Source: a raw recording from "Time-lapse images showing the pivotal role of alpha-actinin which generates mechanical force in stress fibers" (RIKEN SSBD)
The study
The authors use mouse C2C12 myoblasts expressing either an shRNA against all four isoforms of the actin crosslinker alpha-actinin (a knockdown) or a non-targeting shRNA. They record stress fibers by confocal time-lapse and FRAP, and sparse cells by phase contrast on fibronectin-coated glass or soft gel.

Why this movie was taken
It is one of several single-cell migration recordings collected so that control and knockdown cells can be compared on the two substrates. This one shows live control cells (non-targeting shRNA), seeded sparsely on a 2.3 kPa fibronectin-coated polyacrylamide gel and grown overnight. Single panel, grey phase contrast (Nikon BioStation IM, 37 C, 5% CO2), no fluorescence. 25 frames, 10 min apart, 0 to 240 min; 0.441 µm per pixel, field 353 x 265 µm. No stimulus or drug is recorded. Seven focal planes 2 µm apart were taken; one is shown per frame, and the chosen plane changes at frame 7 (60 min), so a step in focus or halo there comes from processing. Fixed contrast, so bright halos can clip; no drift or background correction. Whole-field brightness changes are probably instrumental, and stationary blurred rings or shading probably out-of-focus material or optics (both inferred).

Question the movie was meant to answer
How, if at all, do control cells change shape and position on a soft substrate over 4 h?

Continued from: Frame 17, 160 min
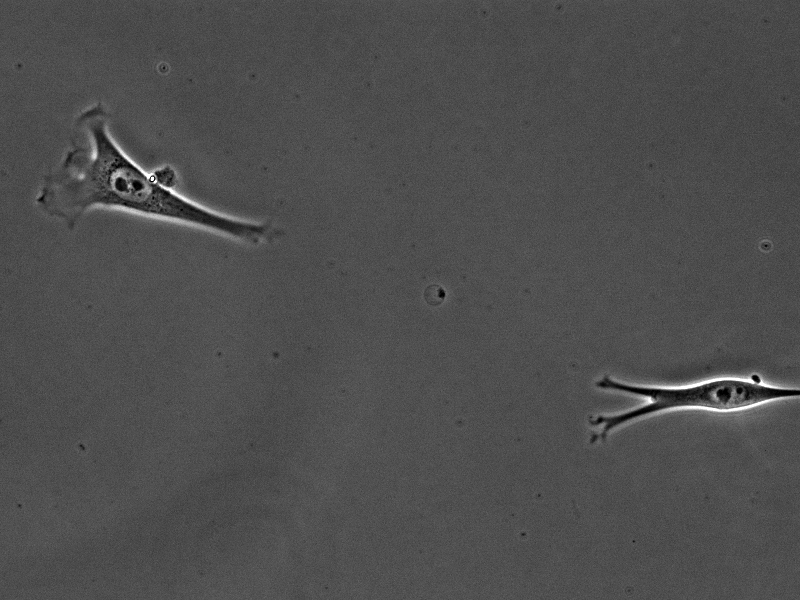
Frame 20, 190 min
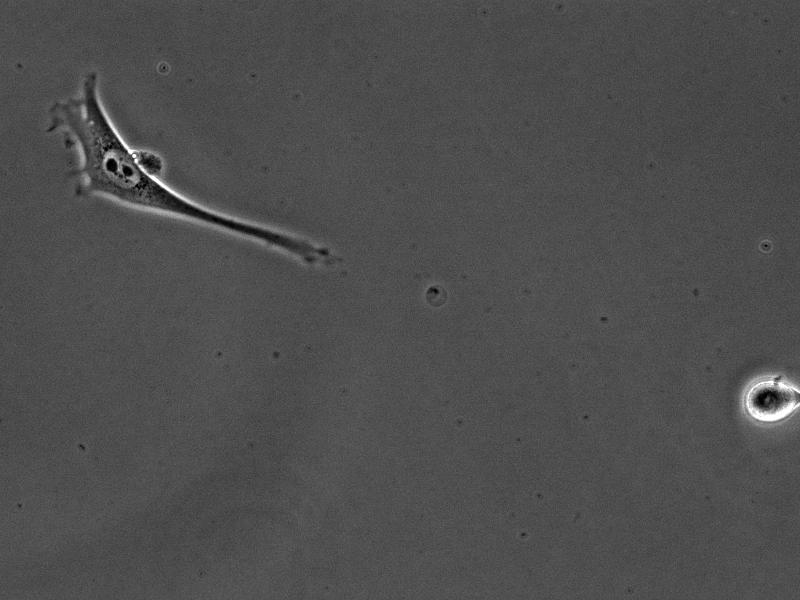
The third myoblast loses its front anchors and rounds up toward its rear. Its prongs gain about 8 µm by 170 min, then by 180 min pull in slightly, shed their ruffled fingers and end in small knobs, so protrusion stops while the body thickens and edges forward. By 190 min all prongs are gone: the front margin has retreated about 70 µm and the cell centre about 30 µm, leaving a bright, rounded body still attached by its tail. Two causes remain open. Mitotic entry dismantles focal adhesions and rounds cells (PMC9106588), and in a sister control recording two cells that rounded this fast, with tails still attached, divided within about 10 min. Those nucleoli had largely dissolved beforehand, however, whereas here they are still distinct at 180 min, so failure of front adhesions under contraction is equally possible.

The original right myoblast stretches from about 107 to 137 µm, mainly rearward. Its splayed tail tip gains about 28 µm, again favouring active protrusion, while its nucleus moves only about 9 µm. Its lamella breaks into narrow arms; one lengthens, one ruffles, and the lowest withdraws by 190 min. Competing anchors probably stall it, so the reversal discounted at 160 min remains possible.

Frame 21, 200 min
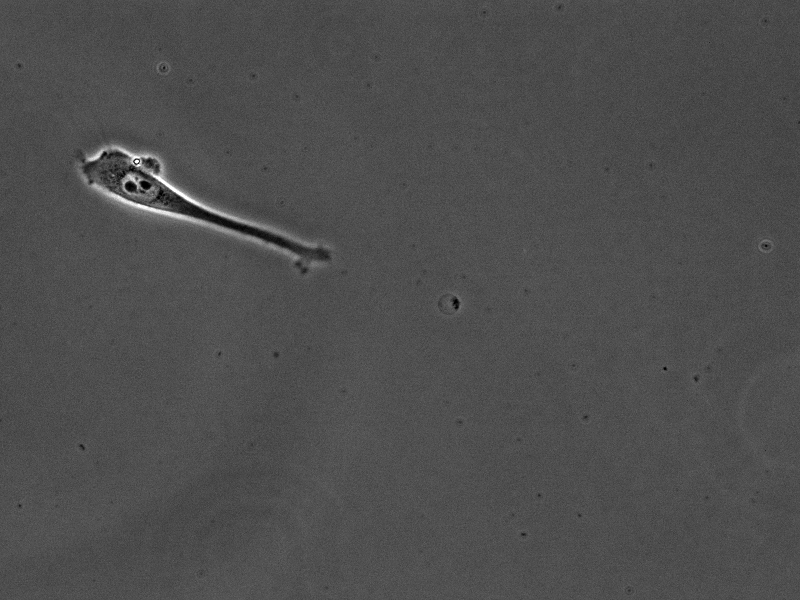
The original right myoblast gives up its front and is drawn back toward its tail, so the reversal left open at 190 min is now more likely. The upper arm retracts by about 33 µm and the ragged front beside it by about 18 µm, leaving a compact end with a few short spikes. The nucleus shifts about 12 µm tailward and the cell shortens from about 137 to 119 µm. The tail tip loses only about 5 µm of its outermost ruffles and becomes a blunt, dense foot with a small side process, so the tail is probably the stronger anchor when myosin II contracts the cell. No new tailward protrusion is visible yet.

The third myoblast leaves view, its front margin moving at least 24 µm. Recoil toward its tail probably carried it, which would fit either failed front adhesions or the loosened grip of a mitotic cell; complete detachment is also possible. The faint, broad ring at the field edge was there before this cell arrived and is probably optical or out-of-focus material, so the cell's fate is unknown.

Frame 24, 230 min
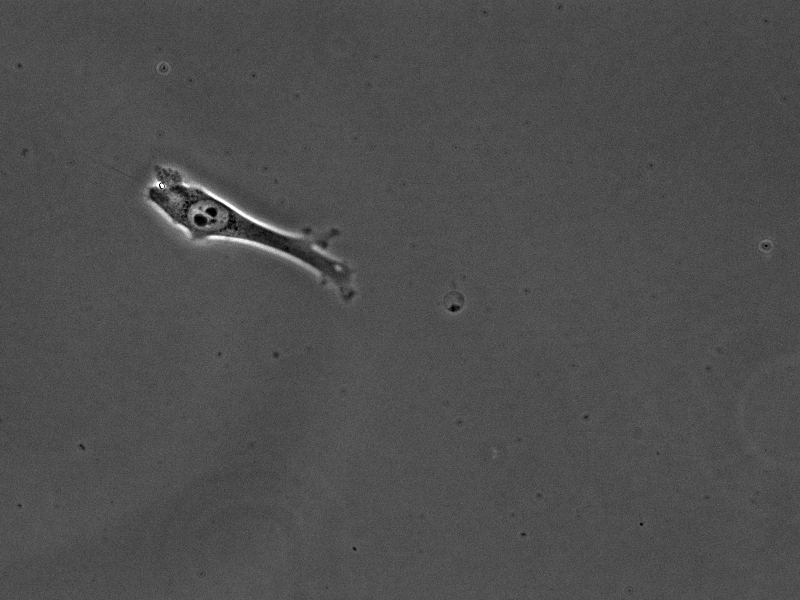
The remaining myoblast reverses polarity: its former tail becomes the front and its old front a tail, confirming the reversal suspected at 200 min. The former tail's dense foot fans into ruffled fingers by 210 min, protrudes farther by 220 min and thickens into a broader arm with side ruffles, a net gain of about 16 µm. The old front briefly pushes out a forked tip, then tapers, so the cell stretches from about 119 to 145 µm by 220 min. By 230 min that end has recoiled about 40 µm, leaving a fine retraction fibre and a 102 µm cell. The nucleus moves about 34 µm toward the new front, with most of the recoil coming after its first steps, so protrusion and traction there probably preceded adhesion failure.

The particle advances only about 16 µm and now sits near the new rear with the clump, suggesting that the attached surface material lags the body.

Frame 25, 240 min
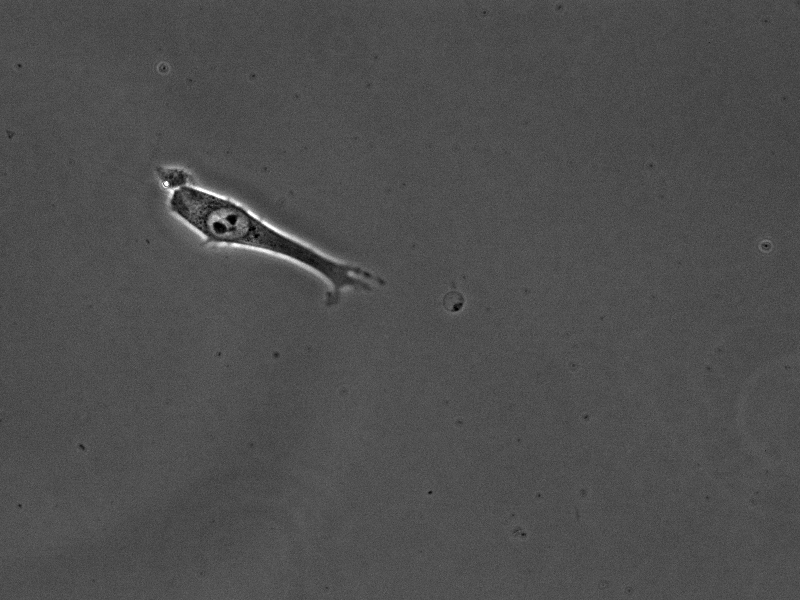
The myoblast keeps crawling in its reversed direction, now as a balanced glide, so the new polarity outlasts the recoil. The foremost finger gains about 11 µm, the nucleus moves about 9 µm and the blunt body rear about 11 µm, holding length near 100 µm. Rear release is probably keeping pace with traction at the front. The broad leading arm loses its side ruffles and resolves into slender fingers plus a splayed side foot, with smooth concave edges between them, so protrusion is probably focused at a few adhesive tips under tension.

The granular clump and particle advance only about 2 µm. The body pulls ahead, leaving them joined at a narrow neck, probably because the clump still grips the gel; shedding is possible but not seen.

Over 4 h, these controls stay polarised only temporarily, cycling through stretching, rear release and gliding. This cell also reverses without visible contact, so large changes in shape and position occur on soft gel even with alpha-actinin expected to be intact.

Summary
These myoblasts crawl by coupling protrusion and adhesion at their ends to contraction of the body. Actin and myosin II are inferred here, because phase contrast shows only shape. The right cell began with three arms and became bipolar by 30 min. It released its rear at 40, 70 and 100 min, stretching or gliding in between. The left cell stretched and collapsed its tail at 50 and 80–90 min, then moved out of view. A third cell crawled in from 80 min, lost its front arms and rounded up by 190 min, and left view by 200 min; whether it lost its grip or was entering mitosis is unknown.

After its lamella collapsed at 130 min, the right cell regrew both ends by 160 min, stalled as they competed, lost its front by 200 min and reversed by 230 min. It was gliding in the new direction at 240 min.

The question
Control cells change shape and position greatly on the soft gel. The right cell's nucleus reached about 240 µm from its start by 180–190 min, then came about 52 µm back by 240 min, ending roughly 185 µm away. Its length varied from about 57 to 145 µm (130 and 220 min), and its form from three-armed (0 min) to bipolar (50 and 100 min) to fan-fronted (160 min) and reversed (240 min). The left nucleus moved about 96 µm by 100 min.

The movie answers clearly for these cells but only partly for the population: only one of three stays in view throughout. In two sister control recordings the main cell kept long arms or tails and ended only about 15 and 60 µm from its start, so travel varies widely between controls. Without knockdown or glass recordings, this movie cannot show what alpha-actinin or softness contributes.

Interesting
1. Tails protrude before releasing or taking over. Outward-moving, often splayed tips (20, 100, 150–190 min) suggest that the rear keeps its own actin and adhesion activity and competes with the front. I am fairly sure of the protrusion, less of the mechanism. Imaging F-actin and paxillin with traction force microscopy would test it.

2. The right cell reverses along its own track. At 240 min about nine-tenths of its area lies on ground it covered between 80 and 130 min, though its axis is tilted about 10° from that at 100 min, and its rear first regrew along retraction fibres. In other cell types, deposited footprints draw cells back over visited ground (PMC8257581), and that could guide this one; or its elongated shape may simply fix the axis. The path is clear; the cause is a guess. Label the deposits, remove them locally and score reversals.

3. A granular clump stays with the right cell for most of the movie, usually carrying the particle, and is joined by a narrow neck at 240 min. It could be a ruffling cell outgrowth, a partly severed fragment or adherent debris. Early ruffling favours living cytoplasm, with moderate confidence. Membrane and F-actin markers plus photobleaching would test continuity with the cell.

